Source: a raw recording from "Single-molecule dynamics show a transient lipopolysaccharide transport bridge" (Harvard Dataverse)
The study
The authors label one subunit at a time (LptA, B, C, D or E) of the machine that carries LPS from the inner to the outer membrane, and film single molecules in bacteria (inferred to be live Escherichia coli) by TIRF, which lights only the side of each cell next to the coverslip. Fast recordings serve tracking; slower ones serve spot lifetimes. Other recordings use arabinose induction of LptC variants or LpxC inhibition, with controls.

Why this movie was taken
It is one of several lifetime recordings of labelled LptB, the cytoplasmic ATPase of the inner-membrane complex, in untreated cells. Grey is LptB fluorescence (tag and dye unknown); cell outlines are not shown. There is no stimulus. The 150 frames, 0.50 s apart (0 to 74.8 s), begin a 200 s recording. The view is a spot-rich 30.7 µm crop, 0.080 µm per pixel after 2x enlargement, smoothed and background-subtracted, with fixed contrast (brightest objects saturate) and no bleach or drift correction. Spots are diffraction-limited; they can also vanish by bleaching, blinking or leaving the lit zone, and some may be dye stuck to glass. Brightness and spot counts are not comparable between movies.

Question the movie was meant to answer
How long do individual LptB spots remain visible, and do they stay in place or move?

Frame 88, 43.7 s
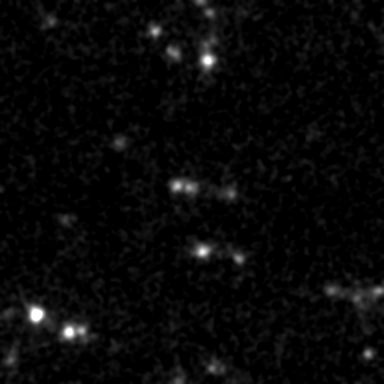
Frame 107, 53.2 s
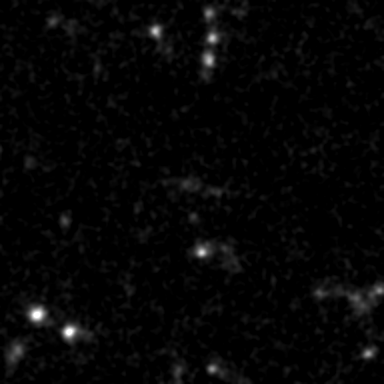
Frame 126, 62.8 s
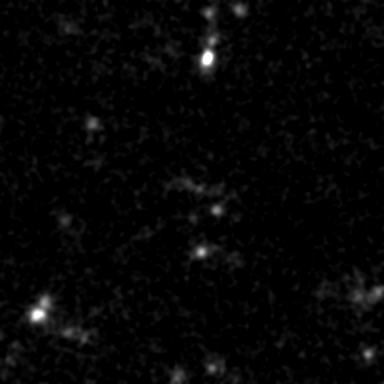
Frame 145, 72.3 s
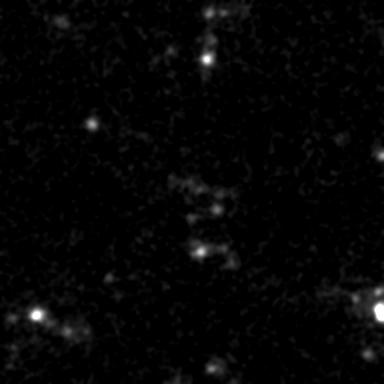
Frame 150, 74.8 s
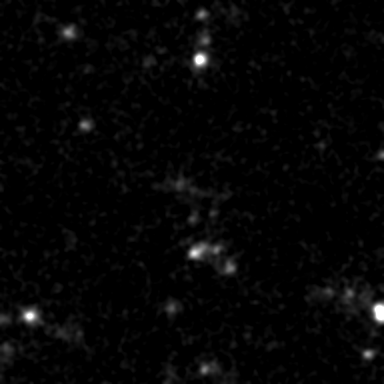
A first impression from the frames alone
LptB occupies three nearly evenly spaced places along one cell axis. In the sheets from 48.7 to 61.7 s this row repeatedly shows three compact spots: one at its far end, one in the middle and the well-noted lower one. By eye they are roughly 1.8-2 µm apart. A similar three-spot layout is already visible at 23.1-29.6 s, and the far-end spot recurs in nearly every sheet from 19.1 to 74.8 s. It moves with the lower site at the end, so it is probably in the cell. The notes follow only the lowest site. Recurrent, regular places suggest preferred envelope positions, for example poles and midcell or future division site, or patches rich in LptD. Two end-to-end cells, or exclusion by the nucleoid or wall-growth zones, would also give spacing. The spacing is seen; its cause is a guess.

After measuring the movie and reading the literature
Three recurring LptB spots, regular spacing unproven
In one of five movies scored, one row of three LptB spots persists in every part of the recording, but whether all three lie in one cell is unknown and three randomly placed spots would be about as evenly spaced in roughly one case in ten to one in four.

Two tests come first because they cannot be completed. Whether the row lies in one cell needs outlines of this field, and there are none. Whether the source paper shows it is unknown, because it could not be opened.

LptB is the ATPase that drives LPS out of the inner membrane. Pauses at fixed, evenly spaced places would suggest an organised export layout. The first reader proposed this for one row of three spots.

The row is real. In 10 of 10 consecutive blocks of the movie there is a top, a middle and a low peak, and single frames show all three in 91 of 97, 25 of 26 and 25 of 27 frames of its three parts. Averaging did not create it. My first draft called the middle place unstable; that was wrong. It recurs at one position, with a second position about 0.7 µm away used mainly in frames 51-90. Gaps are 1.5-2.2 µm. Averaged maps give ratios of 1.12-1.14, single frames 1.13-1.48. The top spot is one long stay; the low place empties twice and refills, the second time 0.4 µm away.

The cell is uncertain. A second, horizontal strip of glow, about 3.5 µm long, begins at the top spot, and its mid-strip signal stays steady while the vertical gap fades to 0.41. Against two cells, the early vertical strip runs unbroken to the top spot and the spot's fluctuations follow the vertical strip slightly more (0.28 against 0.08). The end jolt carries spots across the field, so it excludes glass dye for these three but not either cell. I put one strip or two at even odds. Background subtraction, which probably left a dark patch beside the top spot, may affect this. The crop was chosen for many spots, so striking rows are favoured.

Regularity is not established. Random points match the averaged evenness in 9-14% of draws, before allowing for choosing this row. Across five movies 25 of 64 linked triples were near-even, 39% against 34% expected; the ratio distribution differs from random (p=0.010), but triples overlap. In 11 other cells from three movies, 45 long-lived sites gave no clear axial preference (p=0.059), with low power for a partial one.

The nearest paper opened reports LptD islands randomly distributed over the outer membrane (PMC11912417). What remains new is a single row of persistent LptB places. Its persistence is seen; one-cell origin, preference and cause are untested. An ordinary arrangement of long-lived spots is the likeliest account (about 60%).

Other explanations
1. Row made by two touching cells, the top spot being the end of the horizontal strip (compatible with the best explanation; about 50%). For: that strip starts at the top spot, is about 3.5 µm long and has mobile spots; its mid-strip signal is steady (end/start 1.18) while the vertical gap fades to 0.41. Against: in frames 1-10 the vertical strip runs without a dip through y 12-20 (41-46 grey levels), against about 25 along the horizontal one; top-spot fluctuations correlate more with the vertical gap (r=0.28) than with the horizontal strip (r=0.08), though the regions are not matched for distance and the filter is shared. A dark patch beside the top spot, probably over-subtracted background, could sharpen the apparent end.
2. Top spot in the vertical strip, then about 6 µm long: one long cell or two end to end (about 50%). Then the top is near a pole, but the low spot is about 2 µm from the other end. No clear constriction in the width profile, which corrects my earlier remark.
3. Preferred envelope places, such as LptD islands (about 15%). For: recurrence, including refilling near the low place. Against: no clear axial preference in 45 sites from 11 cells (12 segmented, 1 without sites) in 3 movies, p=0.059, few at midcell (2 of 45). The cell in question was not segmented, sites include repeats, and a half-strength pattern would be missed.
4. Glass-bound dye (under 5%). Top, middle and low moved about 6-8 px with the end jolt; two probably glass-bound spots moved 0.5 px.

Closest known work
Nearest opened: PMC11912417 (passages): LptD in E. coli forms islands described as randomly distributed in the outer membrane. Same: discrete Lpt places, no regular rule. Differs: LptD by antibody and 3D-SIM, not live LptB. Left as new: only a single row of three persistent LptB places, with no shown rule.
PMC11898776 (opened, passages): new LPS enters along the cylinder and at the division site, not at old poles. Differs: follows LPS, not LptB.
PMC8620860 (opened, passages): BAM foci in the lateral wall and at midcell. Differs: another machine.
PMC10842706 (source): not openable; only its title and citation are known.

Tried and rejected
Withdrawn from my first draft: "middle is not one place", "evenness lasts about 12 s", the 75% for two cells, the "artefact" label, and a narrowing of the strip near y 45-50.
Tests for one cell: ridge brightness over the whole movie equal (24 and 24); early profile and correlation lean vertical, fading differs between the strips; end jolt does not discriminate, because the horizontal strip's other end is too noisy and spots across the field moved together. Needed but impossible here: outlines or a septum marker for this field, and the remaining 125 s.
Triple counts: totals were below random in 15 of 15 windows, but random sites fell only on lit area while real ones include isolated spots, so this comparison is biased and I use fractions. Near-even counts exceeded random in the main movie's frames 49-97 (2 against 1.1). Ratio distribution p=0.010; the test detects an injected one-third excess.
Pole/midcell test: p=0.059, weak power. Random-spacing null: gap ratio 1.11 or less in 8-10% of draws, 1.30-1.36 in 20-29%.
Drift: site displacements differ in direction and whole-frame phase correlation (up to 4.7 px) is confounded by changing spots. No duplicated frames.

